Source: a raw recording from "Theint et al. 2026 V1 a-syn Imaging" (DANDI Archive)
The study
Lewy body dementias involve alpha-synuclein aggregates in cortical neurons and impaired visual perception. The authors inject primary visual cortex (V1) of Thy1-jRGECO1a mice with alpha-synuclein pre-formed fibrils, which seed aggregates, or a control solution, then image the awake mice through a cranial window over the following months.

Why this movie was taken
It is one of many recordings of spontaneous or visually evoked activity. Mouse 594, awake and head-fixed, is filmed in upper layers of V1 by two-photon microscopy, 3 months after injection; the file does not say which injection it got. Left: jRGECO1a fluorescence, brighter when neurons and their processes fire; it does not report aggregates. Right: dF/F over each pixel's 30th percentile in the clip, 0% black to +61% white; faint flickering grain is photon noise. By protocol, gratings in one of 8 directions appear for 1 s with 3 s of gray between; onset times and directions are not in the file. The clip covers 59.6 s of a longer recording, about 0.4 s per frame (4 raw frames averaged), so brief events are blurred. Frames are rigidly aligned; motion in depth and bleaching are uncorrected. Pixels are 1.1 µm.

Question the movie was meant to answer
What activity, if any, do V1 neurons and processes show while the mouse views gratings, and where and when? The clip was not chosen for its content and may be uneventful.

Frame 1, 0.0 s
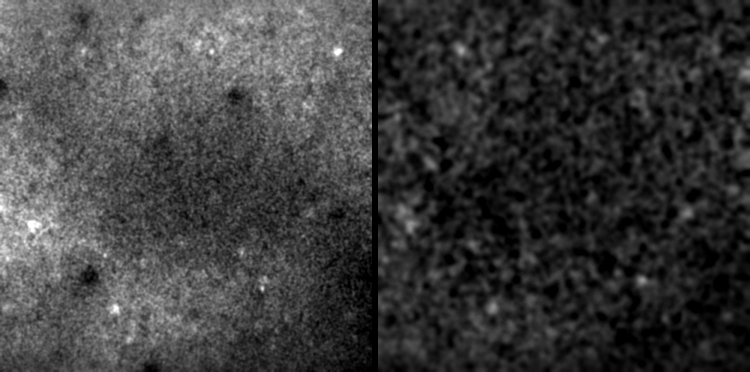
The tissue is the upper layers of primary visual cortex in an awake mouse, where pyramidal-cell bodies lie within neuropil, a dense felt of dendrites and axons. Thalamic and local inputs normally drive these excitatory cells, many of which prefer particular grating orientations or directions. When a cell spikes, calcium enters through voltage-gated channels and binds jRGECO1a, which brightens quickly and fades over some hundreds of milliseconds. The experiment asks whether seeded alpha-synuclein aggregates alter this activity, but the injection here is unknown and the sensor cannot show aggregates.

At this moment the network looks largely quiet. Diffuse neuropil fluorescence dominates, with a few compact bright structures that are probably small somata or dendrites crossing the plane. The dark, roundish gaps are probably vessels seen end-on, and the broad dim centre may reflect an overlying vessel or uneven expression rather than silent neurons. Modest dF/F elevations coincide with several bright structures, including the cluster at the left edge, so a few cells or processes may hold slightly raised calcium. The bright spot near the upper right lacks a clear rise, showing that resting brightness alone is not firing. One frame cannot separate weak activity from noise or slight depth motion, nor tell gray screen from grating.

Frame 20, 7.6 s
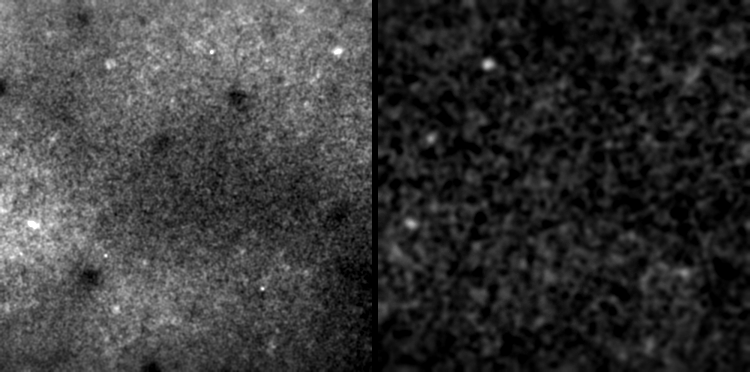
V1's neuropil is recruited twice here, and a few separate cells fire between. Calcium rises across the field at 0.4 to 0.8 s. At 4.0 s it rises again, first in the left and lower field (about 17% above baseline, against 4% above), reaches the upper field by 4.8 s and is gone by 5.2 s. Many dendrites and axons probably received shared input, either a grating response or a spontaneous population event; without stimulus times I cannot choose. Small fixed points stay sharp, so depth motion is an unlikely cause.

Single cells follow their own timing. A compact structure beside the lower-left vessel fires strongly at 2.8 to 3.6 s in quiet neuropil, joined late by a cell farther from the vessel, and is silent at 4.4 and 4.8 s. Near the bottom right, one cell rises weakly at 1.6 to 2.4 s and a different, ring-like one at 4.0 to 4.8 s, as expected of a soma whose nucleus excludes the sensor. The left-edge structure is strong at 0.8 and 4.0 s, then again from 5.6 s, weaker now, suggesting repeated bursts. The upper-right structure rises at 1.6 to 2.8 s and peaks at 5.6 to 6.0 s. A cell at upper left has built up since 6.8 s with little neuropil change, so its firing looks sparse rather than network-wide.

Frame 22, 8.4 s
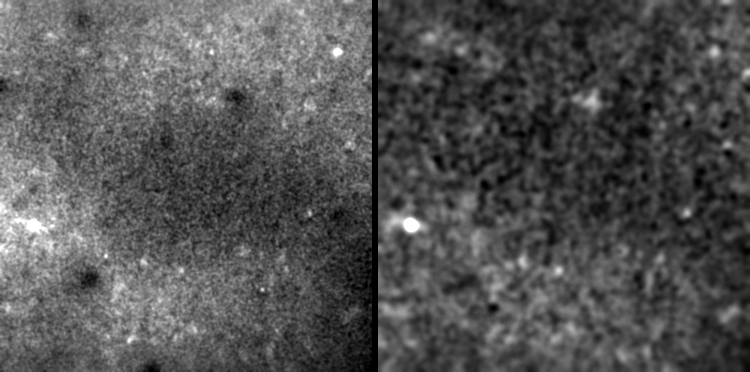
A further population event sweeps the lower neuropil. Its dendrites and axons gain calcium together by 8.0 s and reach about 22% above baseline now, while the upper field again changes less (about 13%). It starts 4 s after the previous event and covers similar territory, which fits the 4 s grating cycle and makes a visual response more plausible. A few events cannot rule out spontaneous activity. The tissue's fine structure stays in register and brightens in proportion, so this is real calcium entry rather than depth motion.

The left-edge structure barely stands out from the active neuropil at 8.0 s, then responds very strongly, with a weaker rise in adjoining processes. It reaches the top of the display scale, as in its earlier bursts, so their strengths cannot be ranked. A small patch beside the upper vessel also brightens. The upper-left cell falls sharply after 7.6 s; Thy1-jRGECO1a in V1 loses half its signal in roughly 110 to 180 ms [PMC6181368], so a fall within one 0.4 s frame is what the end of a burst should look like.

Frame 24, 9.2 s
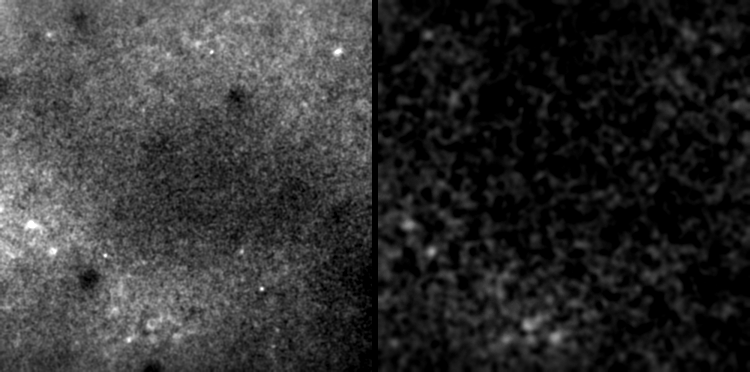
The population event ends, and a small group of cells near the bottom stays active after it. Neuropil dF/F falls through 8.8 s to a low level almost everywhere by 9.2 s, in the upper field as well as the lower, as expected when shared input stops and calcium is pumped out of dendrites and axons. Fixed points remain sharp, so there is no need to invoke a focus change.

The left-edge structure is still at the top of the display scale at 8.8 s and clearly weaker by 9.2 s. The sensor itself would fade faster, with a half-decay of roughly 110 to 180 ms in this type of mouse [PMC6181368], so the cell probably kept firing through most of the event and then stopped.

Near the bottom, several compact spots emerge at 8.8 s as the neuropil dims. One then weakens while its neighbour holds or strengthens, so they do not simply brighten together. Ring-like outlines there suggest somata, perhaps firing late or after the grating ends. A new spot just below the left-edge structure appears only at 9.2 s and needs another frame.

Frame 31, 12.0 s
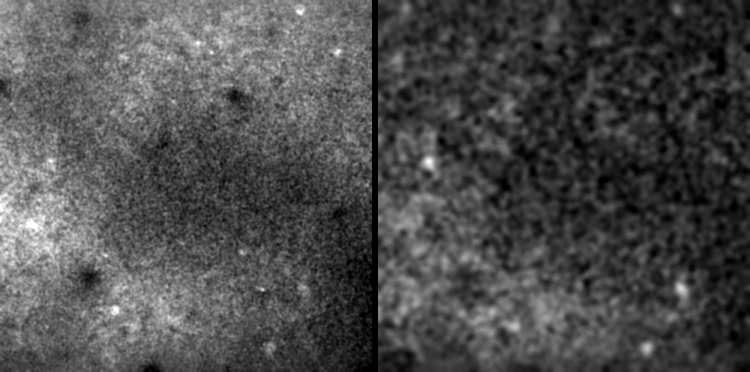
V1 neuropil stays fairly quiet for more than 2 s, then enters another population event by 12.0 s. Dendrites and axons gain calcium across the left and lower field (about 19% above baseline), with a smaller rise in the upper field, while the lower-left vessel stays dark within the active neuropil. Events at about 4, 8 and 12 s match the 4 s grating cycle, so repeated visual drive is now the leading explanation, though without stimulus times a spontaneous rhythm remains possible.

Between events, a few cells fire on their own schedules. A bottom cell stays raised until 11.2 s, too long for one brief transient, so it probably fires repeatedly. The upper-right structure is strongest from 9.6 to 10.4 s and weak by 11.2 s. The structure beside the lower-left vessel fires again at 10.8 s. The spot below the left-edge structure, first seen at 9.2 s, peaks at 9.6 s and is fading at 10.0 s, which fits a short burst. Two lower-right spots, one ring-like and probably a soma, appear by 11.2 s and are strong at 12.0 s. A new left-side spot is seen only at 12.0 s.

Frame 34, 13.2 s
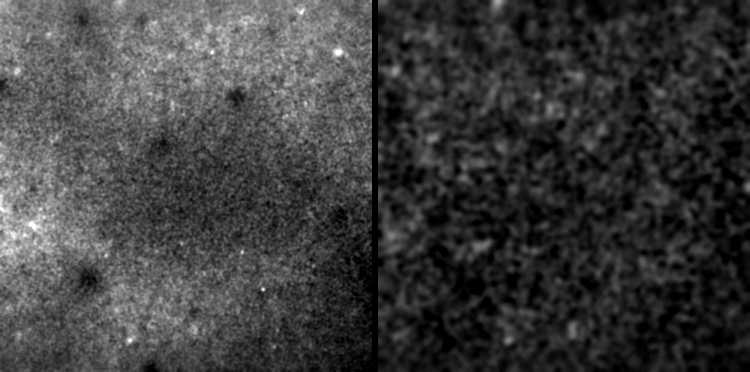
The population event winds down, leaving the upper field last. Dendrites and axons of the left and lower field hold their raised calcium through 12.4 s, dim by 12.8 s and fall to about 7% above baseline now, while the upper field stays near 9%. That course fits input ending and calcium being cleared, as after a brief grating, though stimulus timing remains unknown.

A cell at the left margin, beside the left-edge structure, is raised from 12.4 s through now, strongest in contrast at 12.8 s; it was also active in the rise at 0.8 s. The left-edge structure itself stands out little, so it does not join every event equally. A small upper-field structure is raised at 12.4 and 12.8 s, so it was probably active too, and two spots near the lower-left vessel brighten at the same two times.

The left-side spot from 12.0 s and the two lower-right spots fade within a frame or so. With jRGECO1a losing half its signal in a fraction of a frame [PMC6181368], this fits brief firing that stopped, and the fixed points give no sign of a depth shift.

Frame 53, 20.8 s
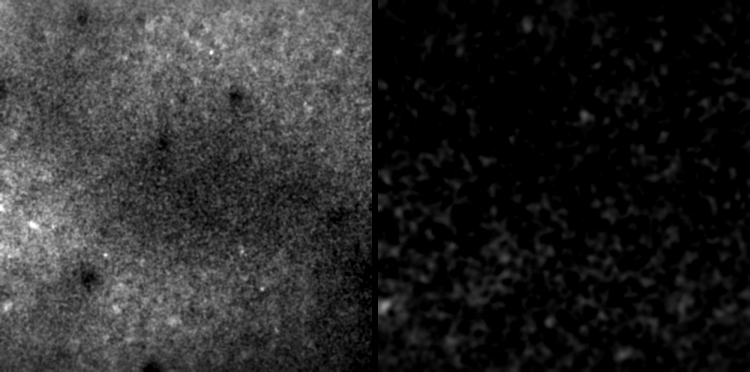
V1 enters another population event at 16.0 s, when the dendrites and axons of the left and lower field gain calcium together; it peaks at 16.4 s and is over by 17.2 s. It begins 4 s after the third-cycle event at 12.0 s, so repeated visual drive remains plausible. The next expected event, near 20 s, is at best a slight lower-field rise at 20.4 s, gone now.

Before it, at 14.0 s, four upper-field structures brighten together for one frame in quiet neuropil. They may share an input; the fixed points stay sharp, so a focus change is unlikely.

The structure beside the lower-left vessel follows another schedule: it is strong from 13.6 to 14.8 s, silent throughout the 16.0 to 16.8 s event, then strong again from 18.0 to 18.8 s. About 10 µm across, it is probably a small soma firing in bursts outside the shared events. A lower neighbour fires at 14.8 s and, most strongly, at 17.6 s, just before the burster resumes.

The left-edge structure rises at 19.6 s, and a cell lower on the left margin stays raised through now.

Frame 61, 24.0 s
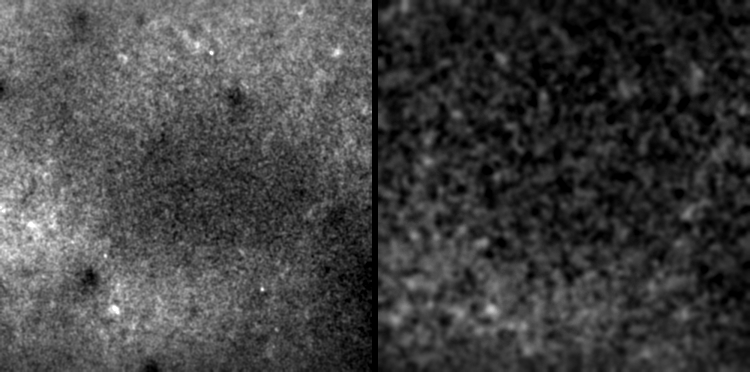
V1 enters another population event at 24.0 s: dendrites and axons across the lower field, most strongly at lower left, gain calcium together (about 15% above baseline, from near zero at 23.6 s), with a smaller rise above. The onset is fast, and it comes 8 s after the last clear event, with the intervening cycle barely answered. This keeps to multiples of 4 s and strengthens the case for visual drive without proving it; a weak cycle could mean a less effective direction or a different arousal state.

A compact structure near the left side fires first, strong from 22.8 to 23.6 s and no longer distinct at 24.0 s, so its activity precedes the shared input. The cell low on the left margin stays raised through 21.2 s, then falls silent. The structure beside the lower-left vessel, the earlier burster, rises at 23.6 s and is still raised at 24.0 s, so its firing can run into the start of a shared event.

A diffuse rise at 21.2 s favours the middle and upper field and wanes by 22.0 s. It lies off the 4 s rhythm and the fixed points stay sharp, so upper-field processes may have received separate, probably spontaneous input.

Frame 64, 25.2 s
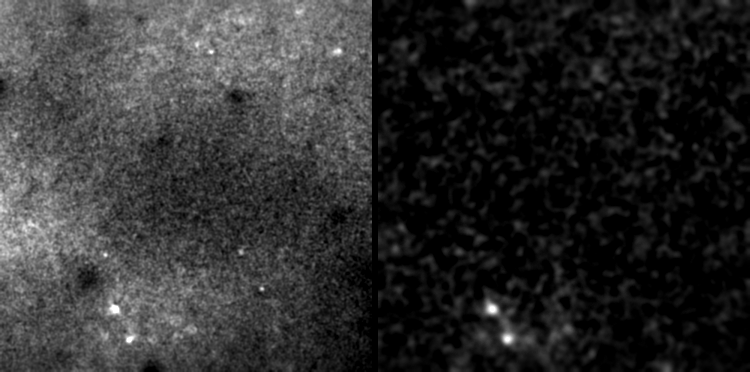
V1's population event fades while two structures beside the lower-left vessel become strongly active. The neuropil keeps modestly raised calcium through 24.8 s, mainly in the lower field, then falls low almost everywhere by 25.2 s. Input has probably ended; jRGECO1a decays quickly enough, by half in roughly 110 to 180 ms in this type of mouse [PMC6181368], for calcium clearance alone to give so abrupt a drop, and fixed points stay sharp.

The earlier burster near the vessel is raised at 24.0 s, indistinct at 24.4 and 24.8 s, then strong now. It therefore pauses while the shared input is on and fires when it ends, as it also did around 16 s. Its lower neighbour is raised by 24.8 s and stronger now, outlasting the neuropil. A faint strand between them suggests two parts of one neuron, or two cells with a process crossing between.

Other structures do the opposite and brighten with the neuropil: the left-margin cell at 24.4 and 24.8 s, and several scattered spots at 24.8 s, all gone now. A left-side structure peaks at 24.4 s, a brief burst.

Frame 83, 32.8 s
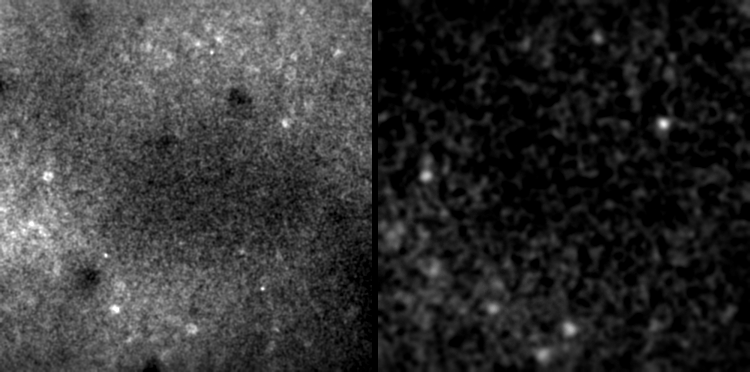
V1 alternates between long firing in single cells and two further population events. The burster beside the lower-left vessel fires from 25.2 to 27.6 s in quiet neuropil, while its lower neighbour weakens after 25.6 s. That divergence makes two separate cells more likely than one neuron, although both are strong together at 30.4 and 30.8 s, with a ring-like bottom cell, and could share an input.

The left and lower neuropil gains calcium from 27.6 to 28.8 s. The burster falls silent as this event develops, and the left-edge structure responds strongly at 28.4 and 28.8 s. Fixed points stay sharp, so both changes are probably real. The whole neuropil then drops below baseline at 29.2 s.

A second event follows from 32.0 to 32.8 s, peaking at 32.4 s in the left and lower field (about 11% above baseline, against 3% above). Both fit the 4 s rhythm. A ring-like soma on the left peaks at 32.4 s and is fading now, while a compact upper-field structure is rising. The ring-like bottom cell is raised again now, after a weak stretch from 31.2 to 32.4 s, suggesting intermittent firing.

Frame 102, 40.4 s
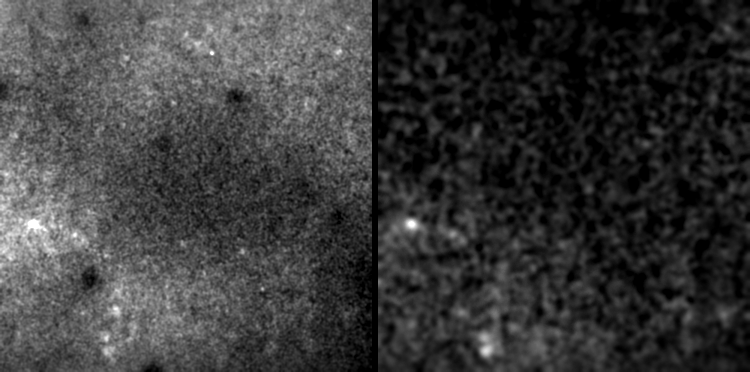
V1's neuropil is mostly quiet for about 7 s, while a few cells fire strongly, before the lower field is recruited again at 40.0 to 40.4 s. Dendrites and axons there gain modest calcium (about 11% above baseline now), while the upper field changes little. The left-edge structure responds strongly, with a fainter patch toward the lower-left vessel that may be its process or a neighbour, and a bottom group of structures brightens too. The timing fits the 4 s rhythm. The cycle near 36 s gives only a faint lower-field rise at 36.8 s, as might happen with a less effective direction or a different arousal state.

The tissue does move in depth at 33.2 and 33.6 s: even the sharp fixed points dim by nearly half, then recover by 34.0 s. Changes at those two moments are therefore unreliable, including the burster's brightness and the loss of the left soma and upper-field structure. These two stay indistinct at 34.0 s, after focus returns, so their firing has probably ended.

The burster beside the lower-left vessel is strong at 35.6 and 36.0 s and repeatedly from 37.6 to 39.6 s, with its lower neighbour, then silent at 40.4 s. The ring-like bottom cell fires at 36.8 s only.

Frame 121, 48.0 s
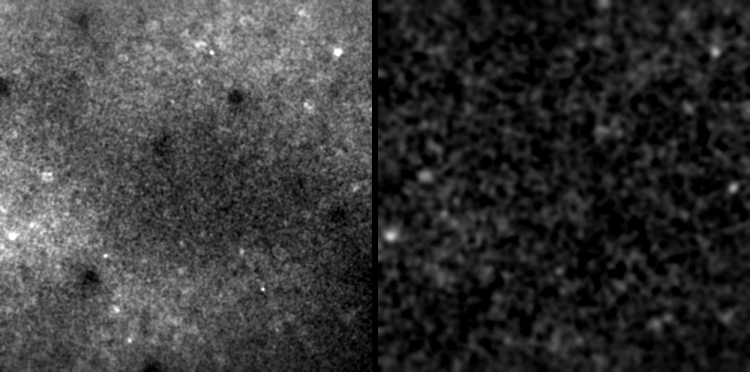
V1 alternates between sparse cell firing and shared neuropil input. The lower-field event of 40.4 s is already gone by 40.8 s. At 42.4 and 42.8 s several separate structures are active while the neuropil stays low: the upper-right one, two others in the upper field, the left-edge one and, more weakly, the pair below the lower-left vessel. Fixed points stay sharp, so they may share a spontaneous drive.

Dendrites and axons of the lower field gain calcium again from 44.0 to 44.8 s, on the 4 s rhythm, strengthening the case for visual drive. The left-margin cell fires with this event, strongest at 44.8 s. The burster is silent then but very strong at 45.6 and 46.0 s, and its lower neighbour peaks at 46.4 s as the burster weakens. This again places their firing after the shared input.

The lower-field neuropil also rises for one frame at 46.0 s, midway between cycles, so not every lower-field rise can be a response to grating onset; it could reflect spontaneous input or local firing.

Now a weak rise begins in both fields, again on the rhythm. The left-margin cell joins once more, with a ring-like soma above it.

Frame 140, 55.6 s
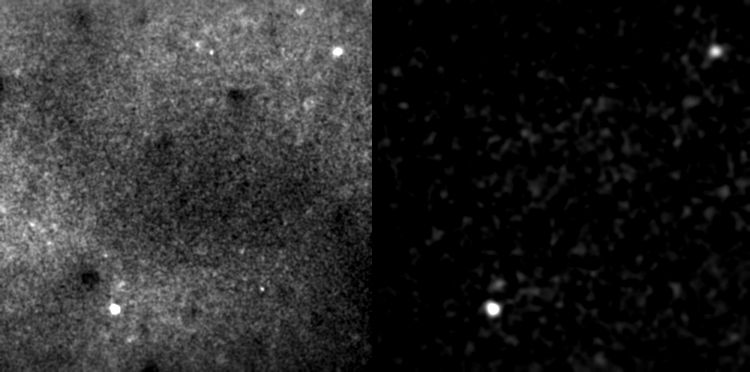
V1 shows two modest shared events here, separated by strong firing in single cells. The rise of 48.0 s continues in the lower field through 48.8 s and is gone by 49.2 s, when the burster's lower neighbour, well below the lower-left vessel, fires in quiet neuropil. A structure on the right of the upper field fires from 49.6 to 52.0 s, too long for one brief transient.

Upper-field neuropil rises on its own at 50.8 and 51.2 s, off the rhythm. Then both fields gain calcium around 52.4 s, about 11% above baseline in the lower field and 9% in the upper, and wane by 52.8 s. The timing fits the 4 s cycle, although the rise is more even than most.

The neuropil then drops roughly 10% below baseline at 53.2 and 53.6 s. Fixed points stay sharp and the lower-left vessel barely changes, so a depth shift is unlikely; withdrawn background input or a change in blood flow could contribute, but the movie cannot tell.

Now the burster beside the lower-left vessel, raised since 55.2 s, fires very strongly, with a faint neighbour above. The upper-right structure fires at the same two moments, while the neuropil stays low. This again supports bursts without shared input.

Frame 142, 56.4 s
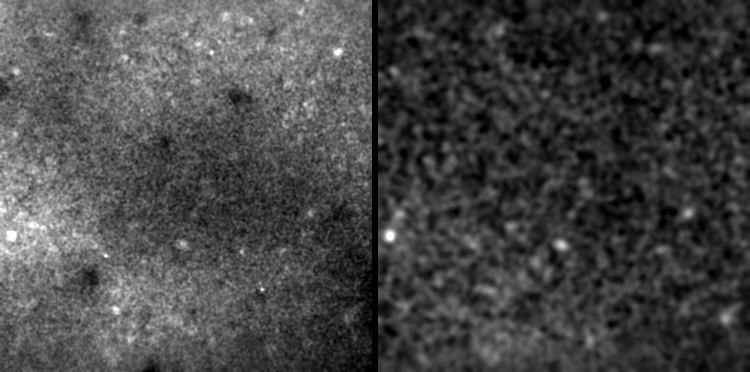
V1 moves from isolated bursts to a shared rise in neuropil calcium. Dendrites and axons of the left and lower field gain calcium first, by 56.0 s (about 10% above baseline, against 2% above); the upper field joins by 56.4 s, as it did in the 4.0 s event. The start fits the 4 s rhythm and the familiar lower-field territory, so a grating response is plausible. Fixed points stay sharp, so the spread to the upper field is probably real, either later or slower input there.

The burster beside the lower-left vessel weakens at 56.0 s and is indistinct now, and the upper-right structure falls even faster. Both declines fit calcium clearance after bursts that end as the shared input begins.

Now the left-margin cell is strongly raised, with a faint neighbour above, as in several earlier events. A compact structure right of the lower-left vessel and two on the right also brighten, and these too have brightened with earlier neuropil rises. All four probably belong to the group of cells that the shared input drives.

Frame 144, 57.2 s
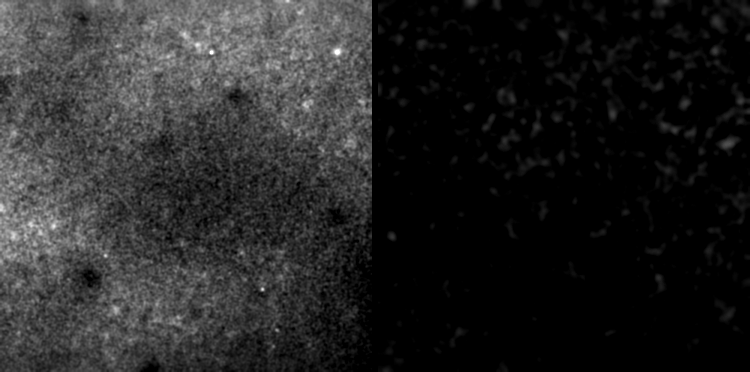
V1's shared input ends, and neuropil calcium falls below its usual level. Dendrites and axons lose part of their raised calcium by 56.8 s in both fields. By 57.2 s, dF/F is below baseline across the lower field, with only weak remnants in the upper and right field. Sharp fixed points keep their brightness at 57.2 s, so the tissue has probably not moved in depth; calcium clearance ends the response, and the extra dip below baseline may reflect withdrawn input, inhibition after the event or a change in blood flow.

The left-margin cell stays very strong at 56.8 s while the neuropil dims around it, so it fires for at least two frames and outlasts the peak of the shared input. It has nearly disappeared by 57.2 s. With a sensor that loses half its signal in roughly 110 to 180 ms [PMC6181368], that fits the end of its burst. The lower of the two right-hand structures also persists at 56.8 s. The structure right of the lower-left vessel and the upper right-hand one have already faded by then, so their responses were briefer.

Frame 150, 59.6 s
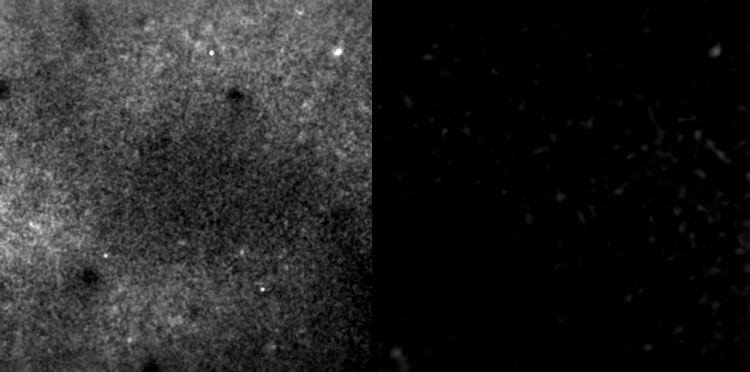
V1 ends the clip with brief firing in a few cells and a diffuse upper-field rise that is probably not a response to grating onset. A compact, partly ring-like structure below the upper-right one, probably a soma and the same cell that fired from 49.6 to 52.0 s, jumps to very high calcium at 58.0 s, stays strong at 58.4 s and is lost by 58.8 s, a plausible pace for the end of a burst. Two left-side structures and one near the bottom are weakly raised at the same two times, so a few cells may share a burst without lower-field neuropil joining.

Upper-field dF/F rises from 58.0 to 58.8 s, wanes by 59.2 s and is below baseline now. It starts about 2 s after the 56.0 s rise, off the 4 s rhythm, and resembles the upper-field rises at 21.2 and 50.8 s. Ring-like somata near the top brighten during it while the upper-right structure stays dim and recovers only now. Fixed points keep their brightness, so cells firing and falling silent explain this better than a depth shift. The clip stops before the next expected response, near 60 s.

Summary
V1 neurons receive shared input through their dendrites and axons, and some of them spike. The resulting calcium entry brightens jRGECO1a, which dims as calcium is cleared. Here, neuropil across the left and lower field rose together about every 4 s throughout the clip: from about 0.4, 4.0, 8.0, 12.0, 16.0, 24.0, 27.6, 32.0, 40.0, 44.0, 48.0, 52.0 and 56.0 s. Most rises lasted about 1 s. The cycles near 20 and 36 s gave little or nothing. The average step was about 8% in the lower field and 3% in the upper, where it sometimes came a frame later.

Sparse compact structures about 10 µm across, probably somata, fired on more individual schedules. One cell at the left margin was strong only during the shared rises. A burster beside the lower-left vessel was mostly active between them (2.8, 18.4, 25.2 to 27.6, 45.6 and 55.6 s). Sharp fixed points dimmed together only at 33.2 and 33.6 s, the one clear depth shift; elsewhere, spots that faded were probably cells falling silent.

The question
The movie answers it largely, though indirectly. It shows recurring left and lower-field neuropil rises (12.0, 24.0 and 44.0 s), and strong firing in scattered structures, often without neuropil recruitment (25.2, 45.6 and 55.6 s). The 4 s locking matches the grating cycle. Two black-screen recordings of the same mouse, at 4 and 6 months, show no such locking; of two other mice viewing gratings, one shows it clearly and one does not. The rise also scales with the labelled tissue, unlike stray screen light. Visual drive is therefore the best explanation, and other work finds that V1 neuropil responds to gratings more reliably than single cells [PMC5519560]. Without stimulus times it cannot give latency or direction preference. Some rises lie off the rhythm: the lower field at 46.0 s, the upper field at 21.2, 50.8 and 58.0 s. The clip says nothing about aggregates or their effect, because the injection is unknown and the sensor cannot report aggregates.

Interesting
1. Some cells fire with the shared input and others between. All 12 strongly active frames of the left-margin cell fell in the first 1.2 s of the 4 s cycle, but only 5 of 39 for the burster and 3 of 25 for the upper-right structure. The latter two could be suppressed by gratings, driven by their offset, or active in gray. I am fairly confident of the timing, not of the cause. Align many trials to stimulus onset and offset, and record pupil, running and gray-only periods.

2. Left and lower neuropil joins shared events more than upper neuropil, which also has rises of its own. This could reflect retinotopy, local input or uneven background; an injection effect is only speculation. The regional bias is secure, its cause unknown. Map retinotopy, measure expression, and compare this field with other depths and control mice.

3. Lower-field responses do not weaken over the minute: the average step is 7.7% over the seven cycles from 4 s and 8.2% over the last seven. Their peaks look smaller only because baseline brightness drifts down by about 5%, perhaps through bleaching. Yet the cycles near 20 and 36 s nearly fail. A poorly effective direction or a lapse in arousal could explain this, with low confidence. Log stimulus direction and track the pupil over many repeats.

